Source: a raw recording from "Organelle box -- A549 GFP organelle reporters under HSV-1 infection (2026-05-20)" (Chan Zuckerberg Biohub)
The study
Live A549 human lung adenocarcinoma cells, each well carrying one of eight GFP-tagged organelle markers, are left uninfected or given mCherry-tagged herpes simplex virus 1 (HSV-1) at MOI 3 and imaged by spinning-disk confocal every 3 h.

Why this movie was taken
It is one of 14 infected fields from well C4 with the EEA1 marker; 9 uninfected fields from well D4 are the control. Nobody chose it for what it shows. Four panels of one field: top left, GFP-tagged EEA1 (early endosomes), the archive's maximum projection, which may not span the cells' whole depth; top right, label-free phase reconstructed from brightfield, one plane; bottom left, the virus's mCherry, which fills infected cells, one plane; bottom right, Hoechst (DNA), one plane. Eight frames, at 0, 3, 6, 9, 12, 15, 18 and 21 h after virus was added; 0.349 µm per pixel. Contrast is fixed, with gamma 0.7 on fluorescence; the brightest parts can saturate. Bleaching, drift and focus are uncorrected, and cells can move, divide or detach unseen between frames. Fields of one well may overlap and are not independent replicates.
Question the movie can be used to ask: over 21 h after virus is added, do the EEA1 signal, cell shape, nuclear DNA stain and viral mCherry change, and if so when and in which cells?

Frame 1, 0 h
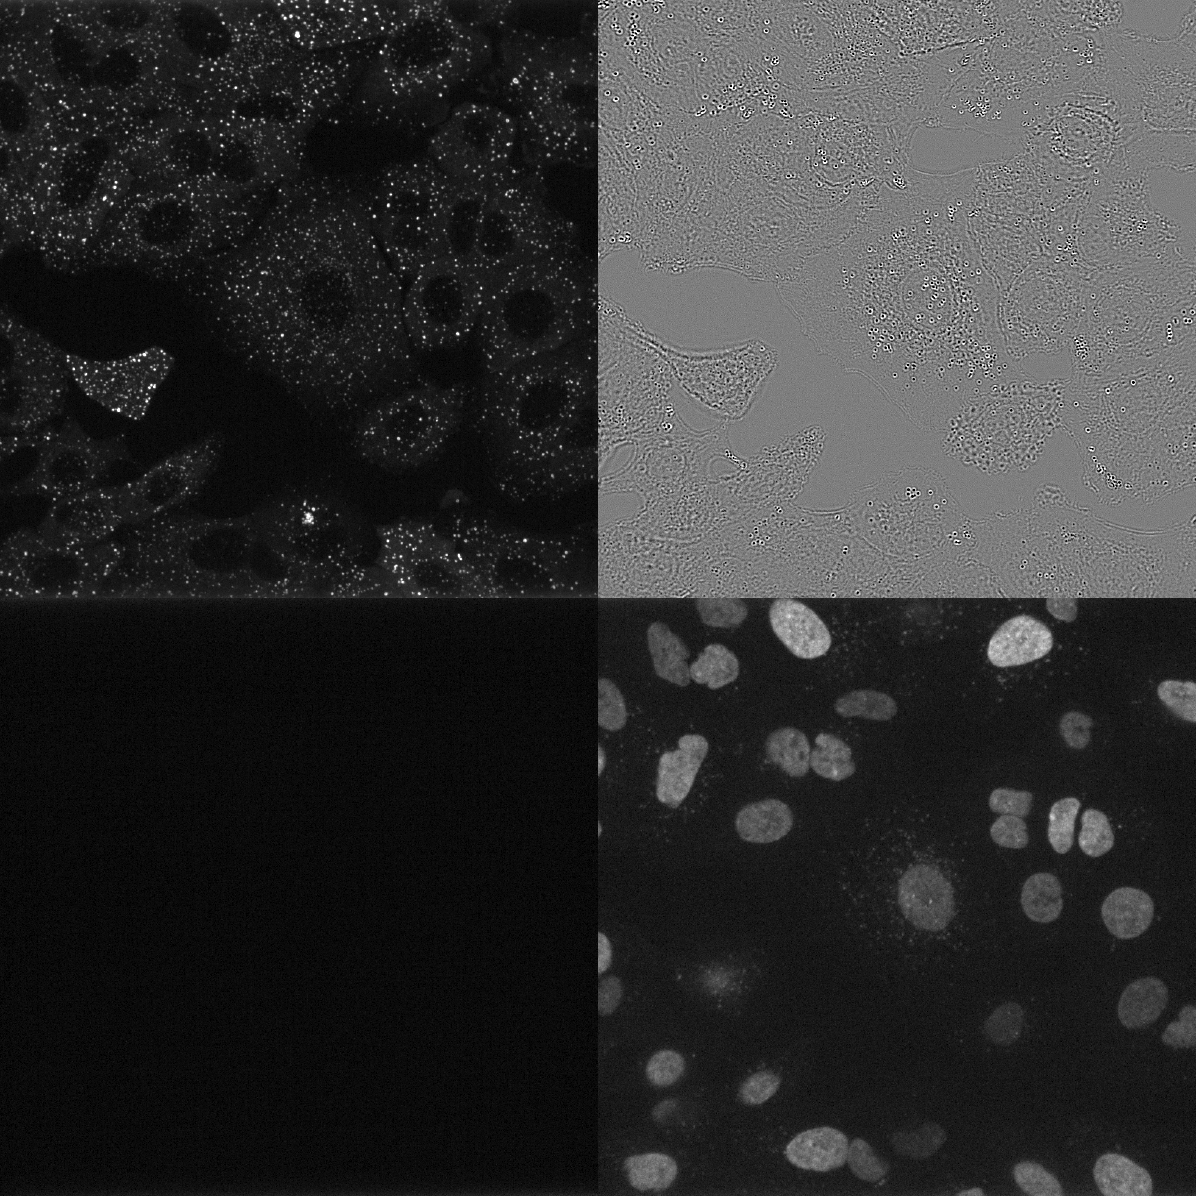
These A549 cells take up membrane and fluid into early endosomes, where the small GTPase Rab5 and the lipid PI3P recruit EEA1, a long tether that helps incoming vesicles fuse before cargo is recycled or sent to lysosomes. EEA1 here marks many separate puncta throughout the cytoplasm, over a faint, probably cytosolic, haze that spares the nuclei, so the early endosomes are dispersed. Levels differ between cells: a small, tapered cell at the edge of a gap is densely labelled, and one cell low in the field holds a bright endosome cluster, before any viral expression.

The cells lie flat and well spread in an incomplete monolayer. Most nuclei are smooth ovals with finely textured DNA; some are lobed or closely paired, perhaps in binucleate cells, and none is clearly mitotic. The large central cell is rich in refractile granules, probably lipid droplets or vesicles, and has faint Hoechst specks around its nucleus, possibly dye trapped in acidic compartments.

HSV-1 must enter, deliver its genome to the nucleus and express its genes there before mCherry accumulates. No cell shows mCherry yet, which means no detectable expression rather than no virus bound. The experiment asks whether infection then remodels endosomes, nuclei and cell shape.

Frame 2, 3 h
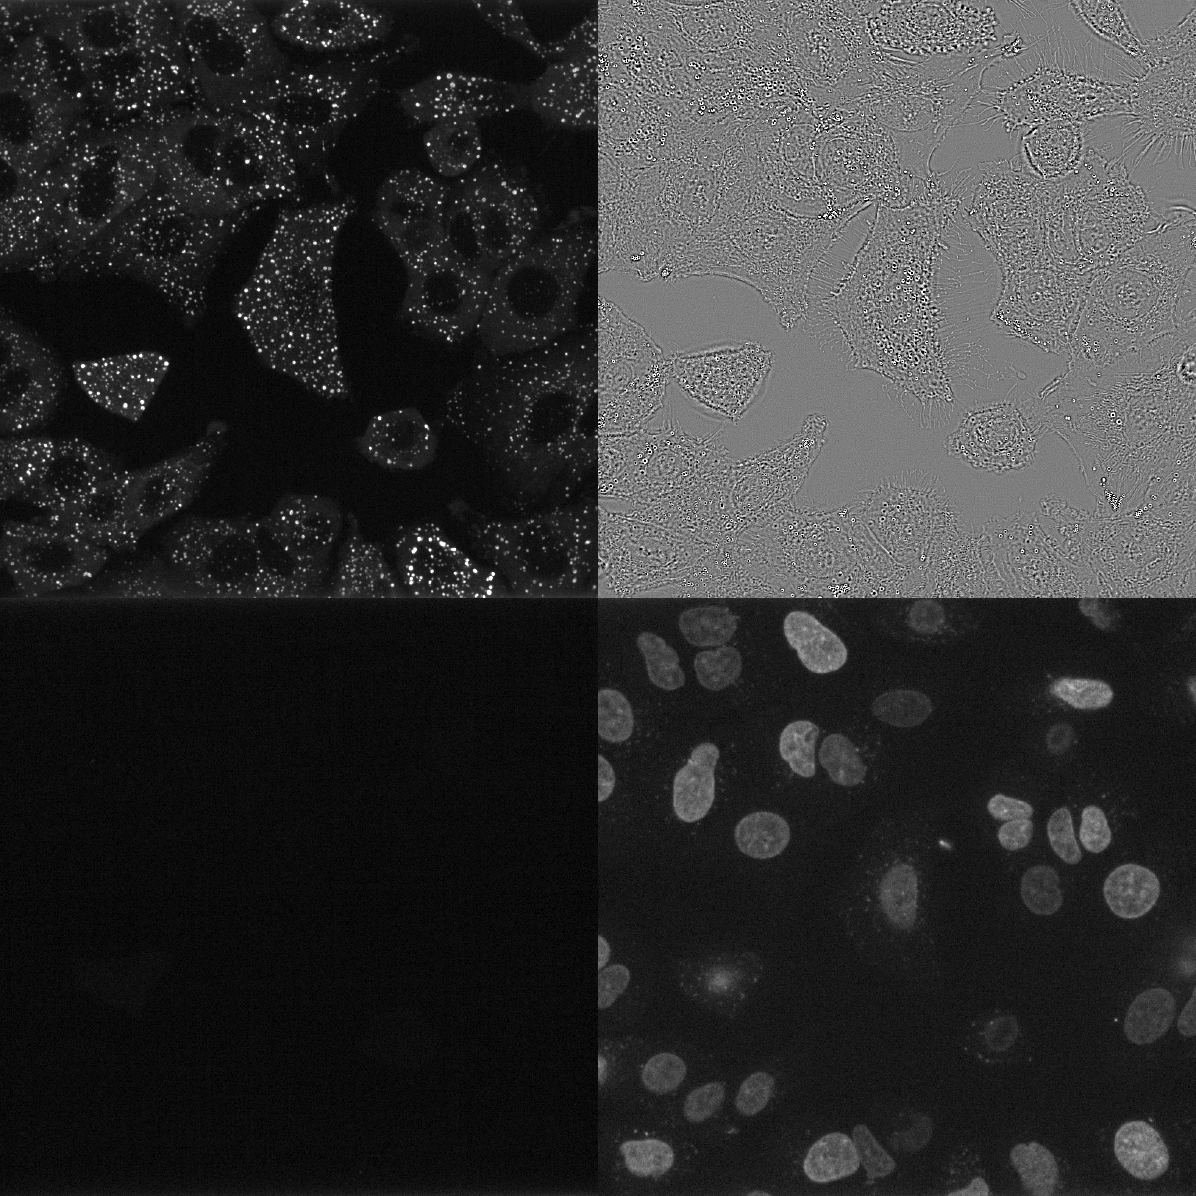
Many A549 cells have pulled in their edges and lost contact with neighbours, probably as actomyosin tension outweighed adhesion. The broad central cell has contracted to a narrow polygon, its nucleus narrowing with it, and fine retraction fibres mark where its margin and others were attached. Uninfected fields spread slightly over the same 3 h while other infected fields also retract, so time on the stage alone does not explain it. HSV-1 entry and early gene expression can disturb adhesion and actin, though a difference in handling between wells remains possible.

EEA1 puncta look larger and brighter in several cells, most strikingly in one at the lower edge; uninfected fields show no such rise. Endosome fusion or slowed maturation could do this, but retraction also stacks endosomes in a projection, as in the central cell, where they now cover the nuclear shadow. The bright cluster seen earlier is gone.

The small tapered cell and, more weakly, two compact cells show an mCherry haze barely above background, probably first viral expression. Both compact cells have dim nuclei with DNA stain toward the rim, perhaps early chromatin margination or a focus difference.

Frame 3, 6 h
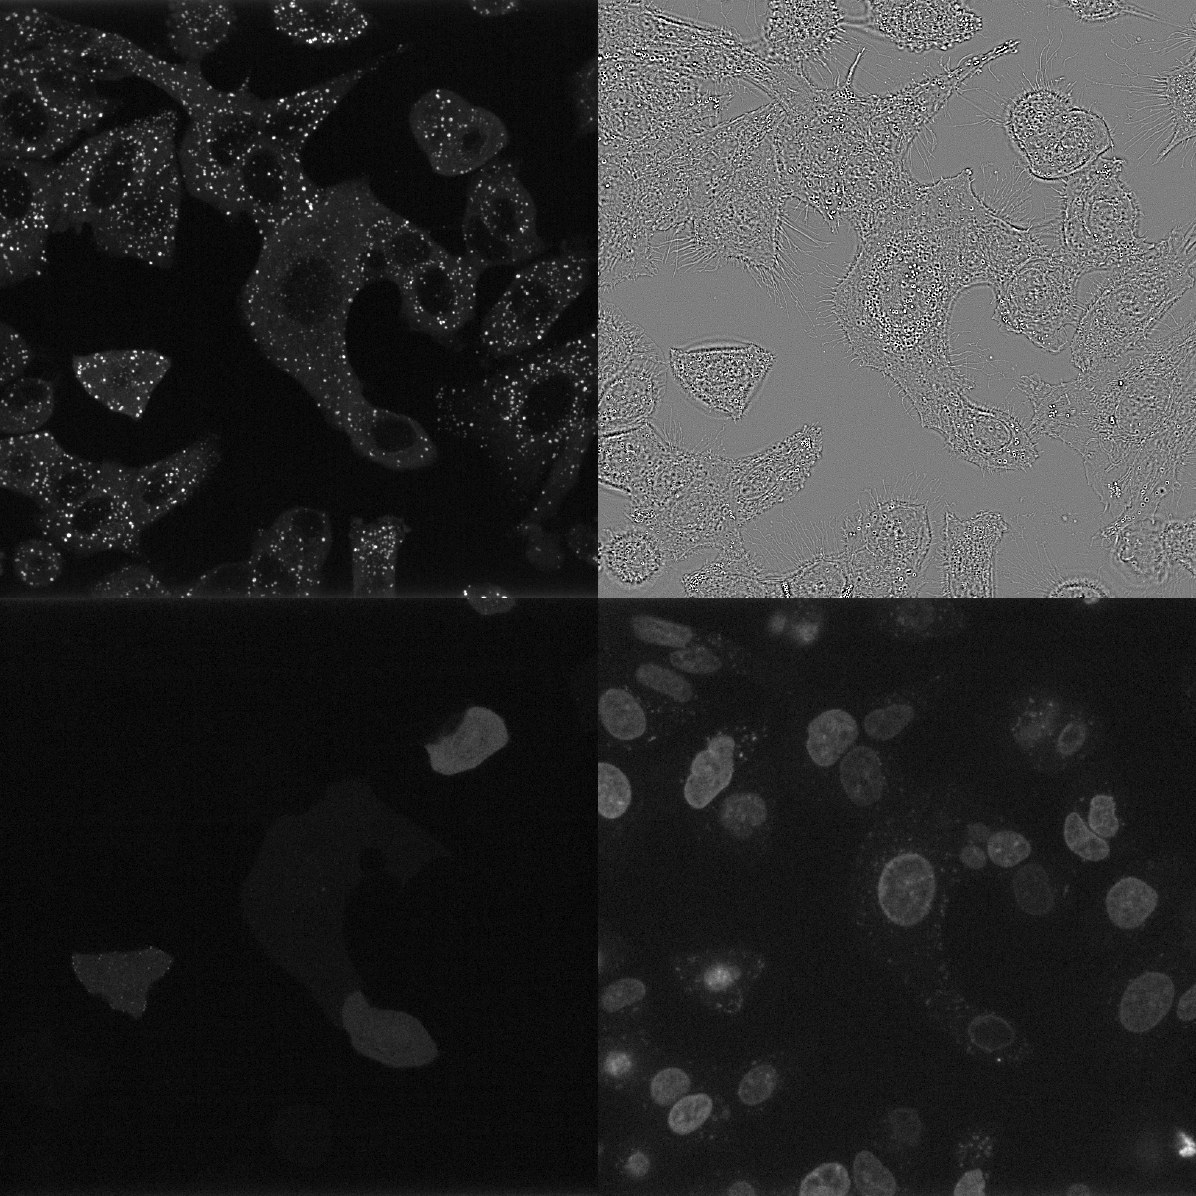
HSV-1 has begun clear gene expression, unevenly across the field. The two compact cells whose DNA lay toward the rim at 3 h now carry the strongest mCherry in the field's interior, supporting early chromatin margination over a focus difference: the lower nucleus is a clear DNA ring around a dim centre. In other HSV-1 infections, growing viral replication compartments push host chromatin outward (PMC6832731). The small tapered cell is now clearly positive, and the central cell faintly so. The uneven timing probably reflects differences in viral dose or cell state.

The central cell has respread and touches the lower compact cell, so its 3 h contraction was reversible; the sharp mCherry step between them argues against fusion. Its nucleus is broader, and its EEA1 puncta have fallen to roughly half their 3 h number, more than respreading alone would give. The lower compact cell has about as many puncta as before, but dimmer. EEA1 may be leaving endosome membranes as Rab5 or PI3P falls. The tapered cell keeps many bright puncta.

mCherry-negative cells also retract, widening the gaps, while uninfected fields keep spreading. Infection before visible expression is therefore a likely cause, not shown here.

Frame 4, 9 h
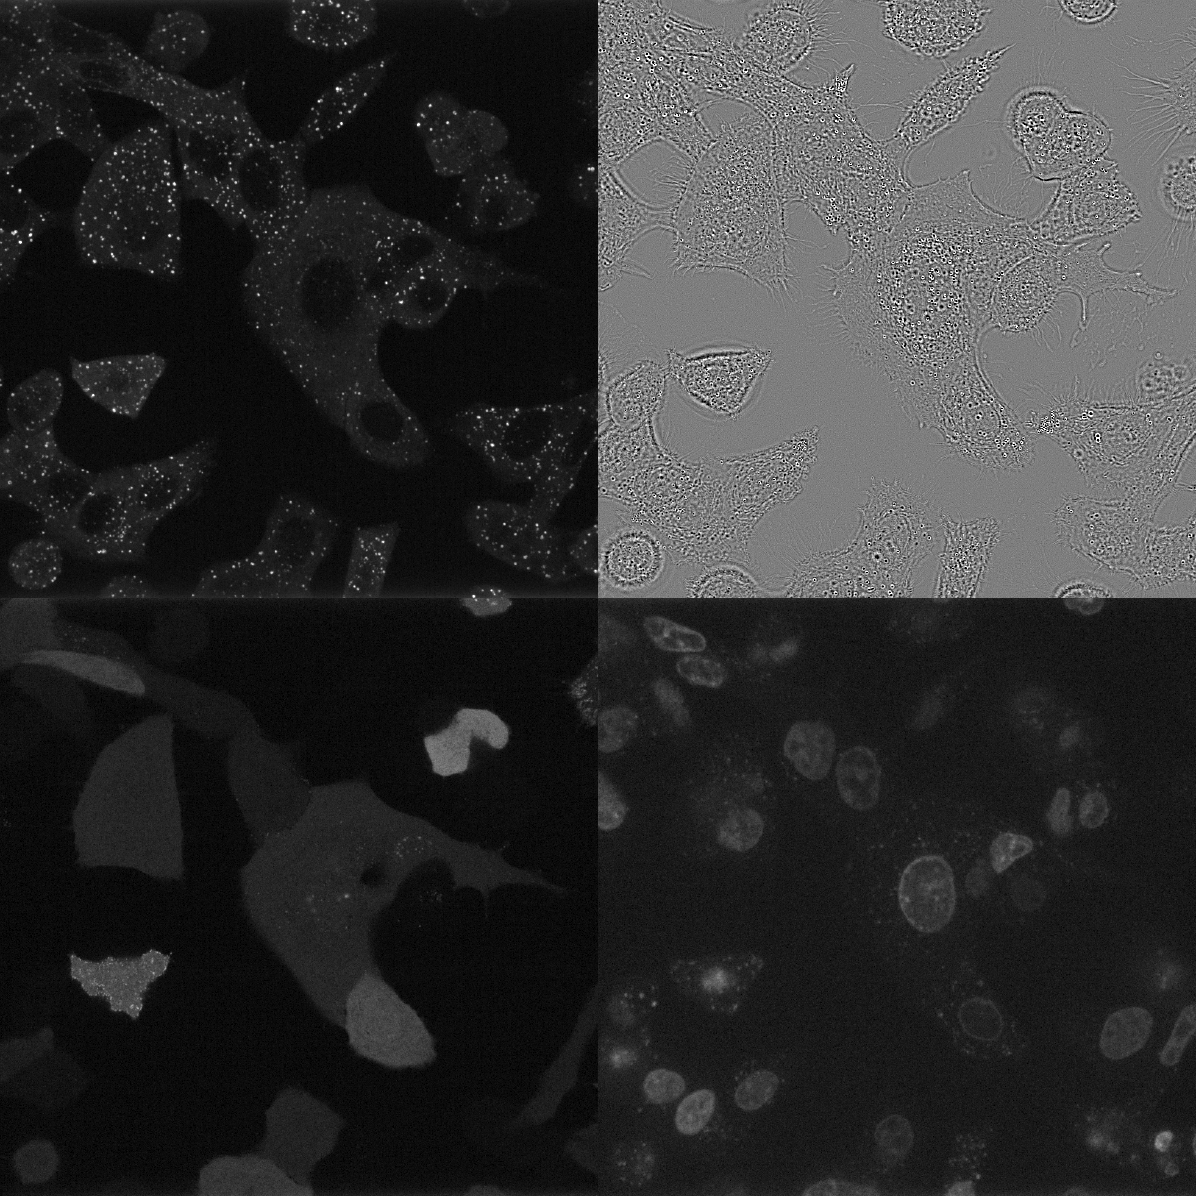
Viral gene expression has spread from a few early cells to much of the field. The wedge-shaped cell, the neighbouring chain and several cells near the lower edge turn clearly mCherry-positive within one interval, while earlier positives brighten. Such a near-synchronous second group fits slower or lower-dose infection by the original inoculum better than cell-to-cell spread, though neither is proven. It also means some mCherry-negative cells retracting at 6 h may already have been infected.

Early endosomes do not vanish when mCherry appears: the wedge cell keeps many EEA1 puncta, whereas the central and lower compact cells remain hazy, the latter now with only a few dim puncta. Endosome loss may therefore follow infection stage, or cell identity.

The central cell's nucleus shows a sharper DNA rim, consistent with chromatin margination, and the lower cell keeps its DNA ring. The central cell curves around an mCherry-poor neighbour and extends a branched process into space left by a cell that moved away or detached. That neighbour's cytoplasm is almost dark, but faint mCherry specks lie over its nucleus, perhaps its own first viral product. mCherry specks in the tapered and central cells could be vesicles or viral assemblies.

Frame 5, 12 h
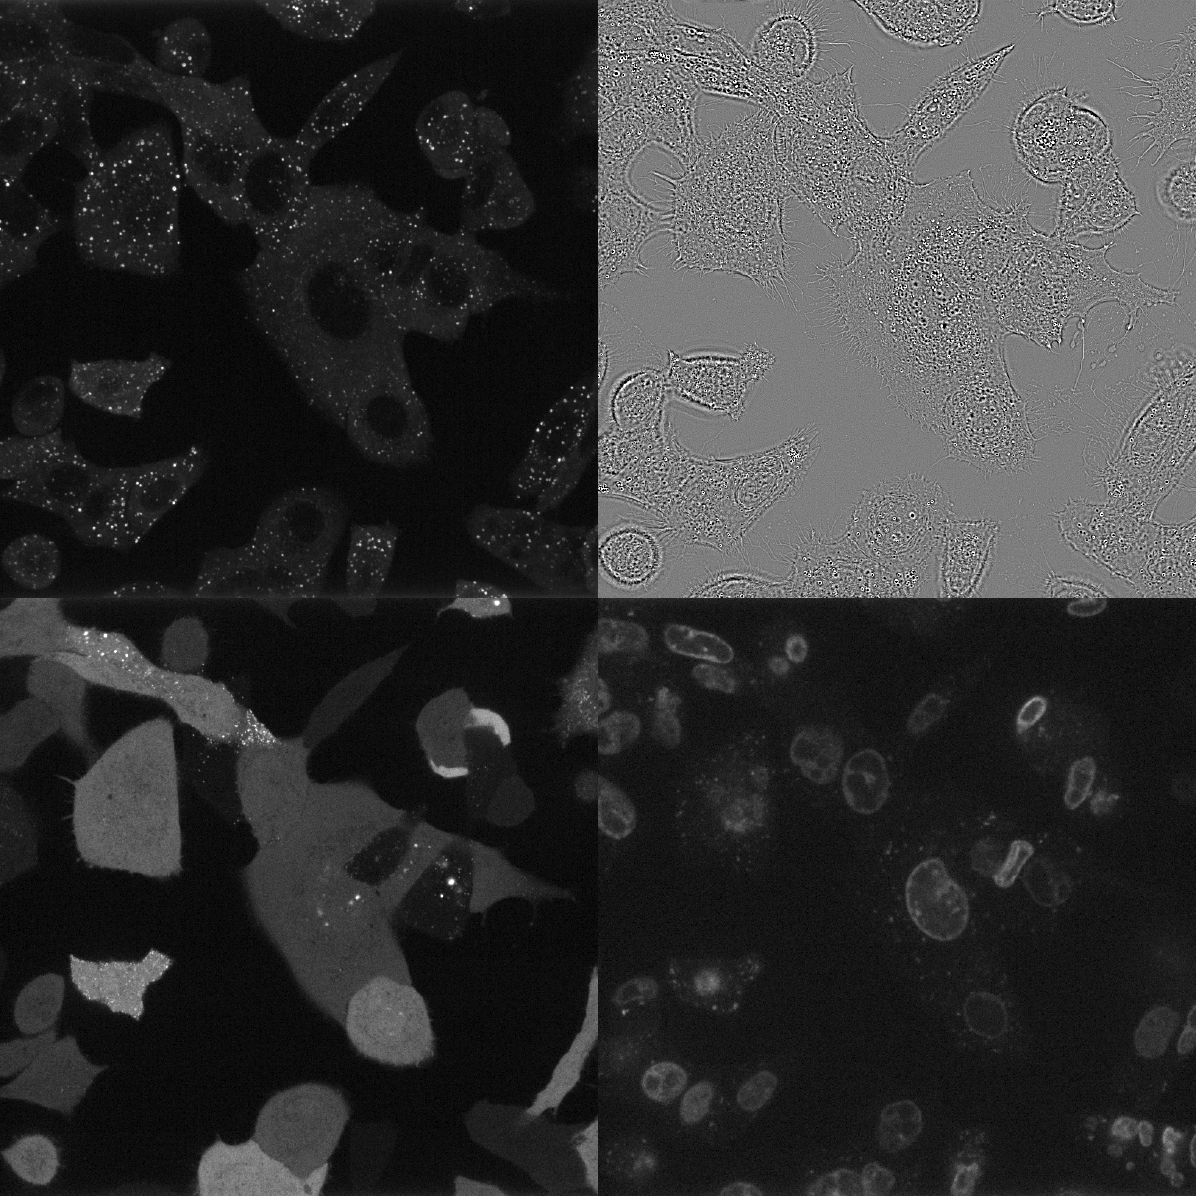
Viral gene expression now reaches most of the field. mCherry rises steeply in the wedge-shaped cell and chain, appears in the spindle-shaped cell, and grows more slowly in the central cell. Nuclei are changing alongside: Hoechst rims around dim interiors are now widespread, including the spindle cell, and the central nucleus is larger and notched. Replication compartments are probably displacing chromatin. One mCherry-poor neighbour also has a dim, ringed nucleus, so margination may precede bright mCherry there.

EEA1 does not track mCherry simply. The wedge cell keeps bright puncta, whereas the chain's look finer and dimmer, favouring stage- or cell-dependent endosome change.

The chain gains dense mCherry specks. In the mCherry-poor neighbour, flattened beside the central cell, the brightest bodies all lie within the outline of the ringed nucleus while the cytoplasm begins to rise above background. That fits the cell's own infection with nuclear viral assemblies better than uptake from neighbours, although one plane cannot exclude vesicles above or below the nucleus. Sharp mCherry borders here still argue against fusion. Near the lower corner, several small, separate DNA bodies share a cell whose outline is intact; they may be micronuclei or a fragmenting nucleus.

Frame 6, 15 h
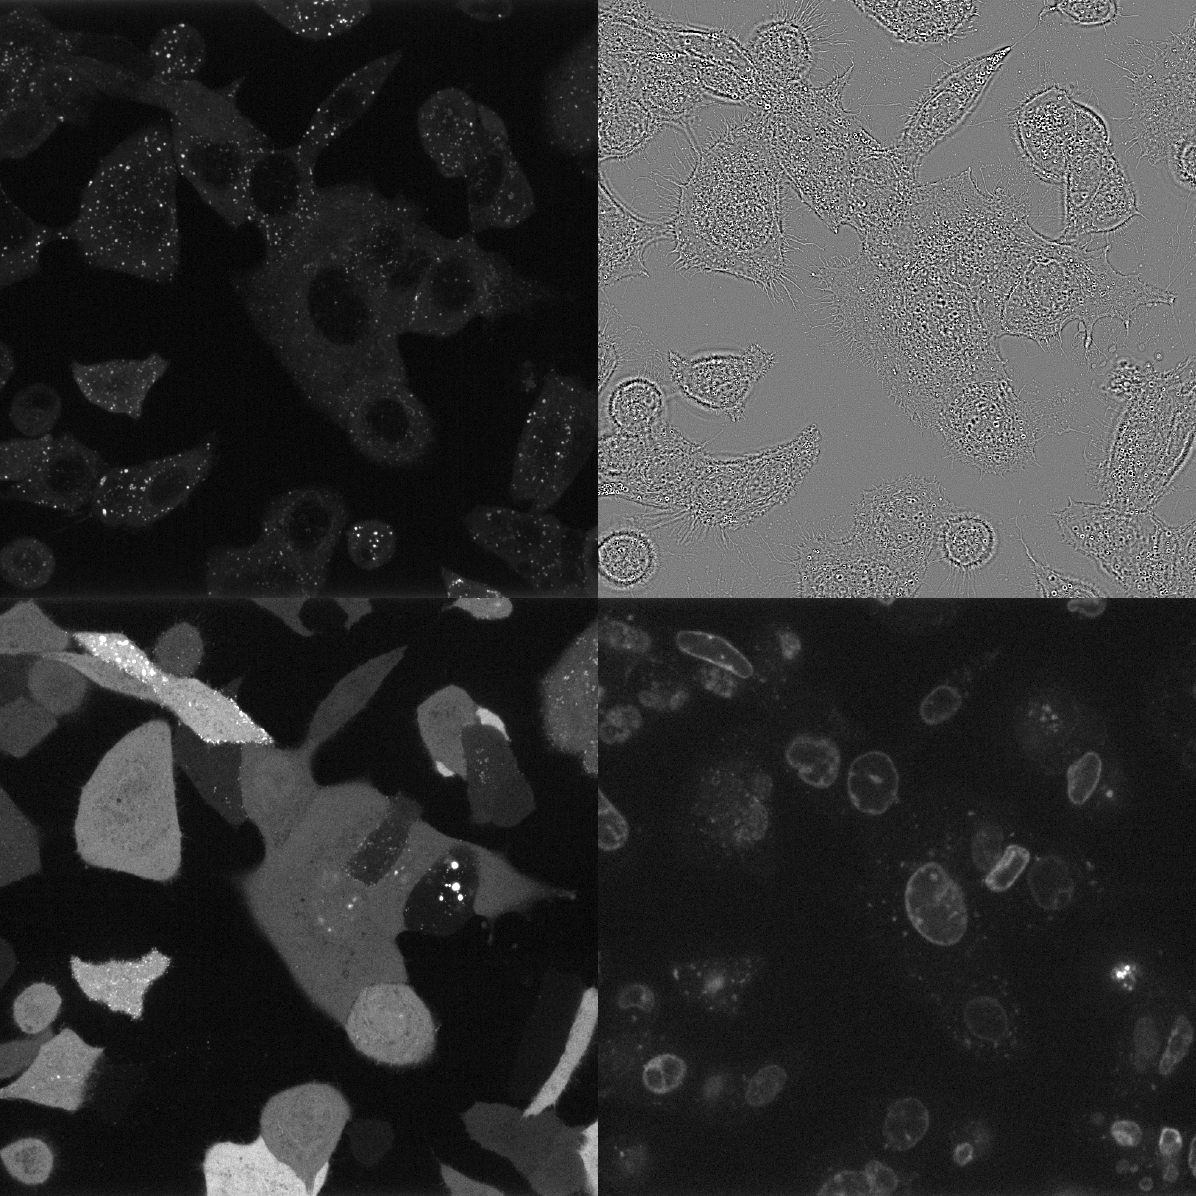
Infected cells keep loading up with viral product, and their early endosomes are now fading further. The wedge cell, which kept bright EEA1 puncta through 12 h, has about as many but smaller, dimmer ones as its mCherry climbs. That favours stage-dependent endosome change over cell identity. Uninfected fields imaged on the same schedule keep their puncta number and brightness, so bleaching is an unlikely cause. A lower-left cell instead holds larger EEA1 clusters, and the small block-shaped cell near the lower edge has rounded up around a few big puncta while its mCherry stays low.

The chain brightens sharply and its mCherry specks enlarge. The mCherry-poor neighbour gains several large bright bodies, again within its nuclear outline, while its cytoplasm rises only slightly; this favours viral assemblies in an infected nucleus over uptake.

Chromatin rims persist in the central and lower compact cells. In the overlapping pair, a later-expressing cell covers more of the early-positive one, leaving smaller bright crescents. The covering cell's ringed nucleus gives way to Hoechst specks like those it showed at 6 h, while its outline and EEA1 puncta stay intact, which favours a focus shift over nuclear breakup. Intensely stained DNA clumps in a ragged mass toward the right suggest a dying cell.

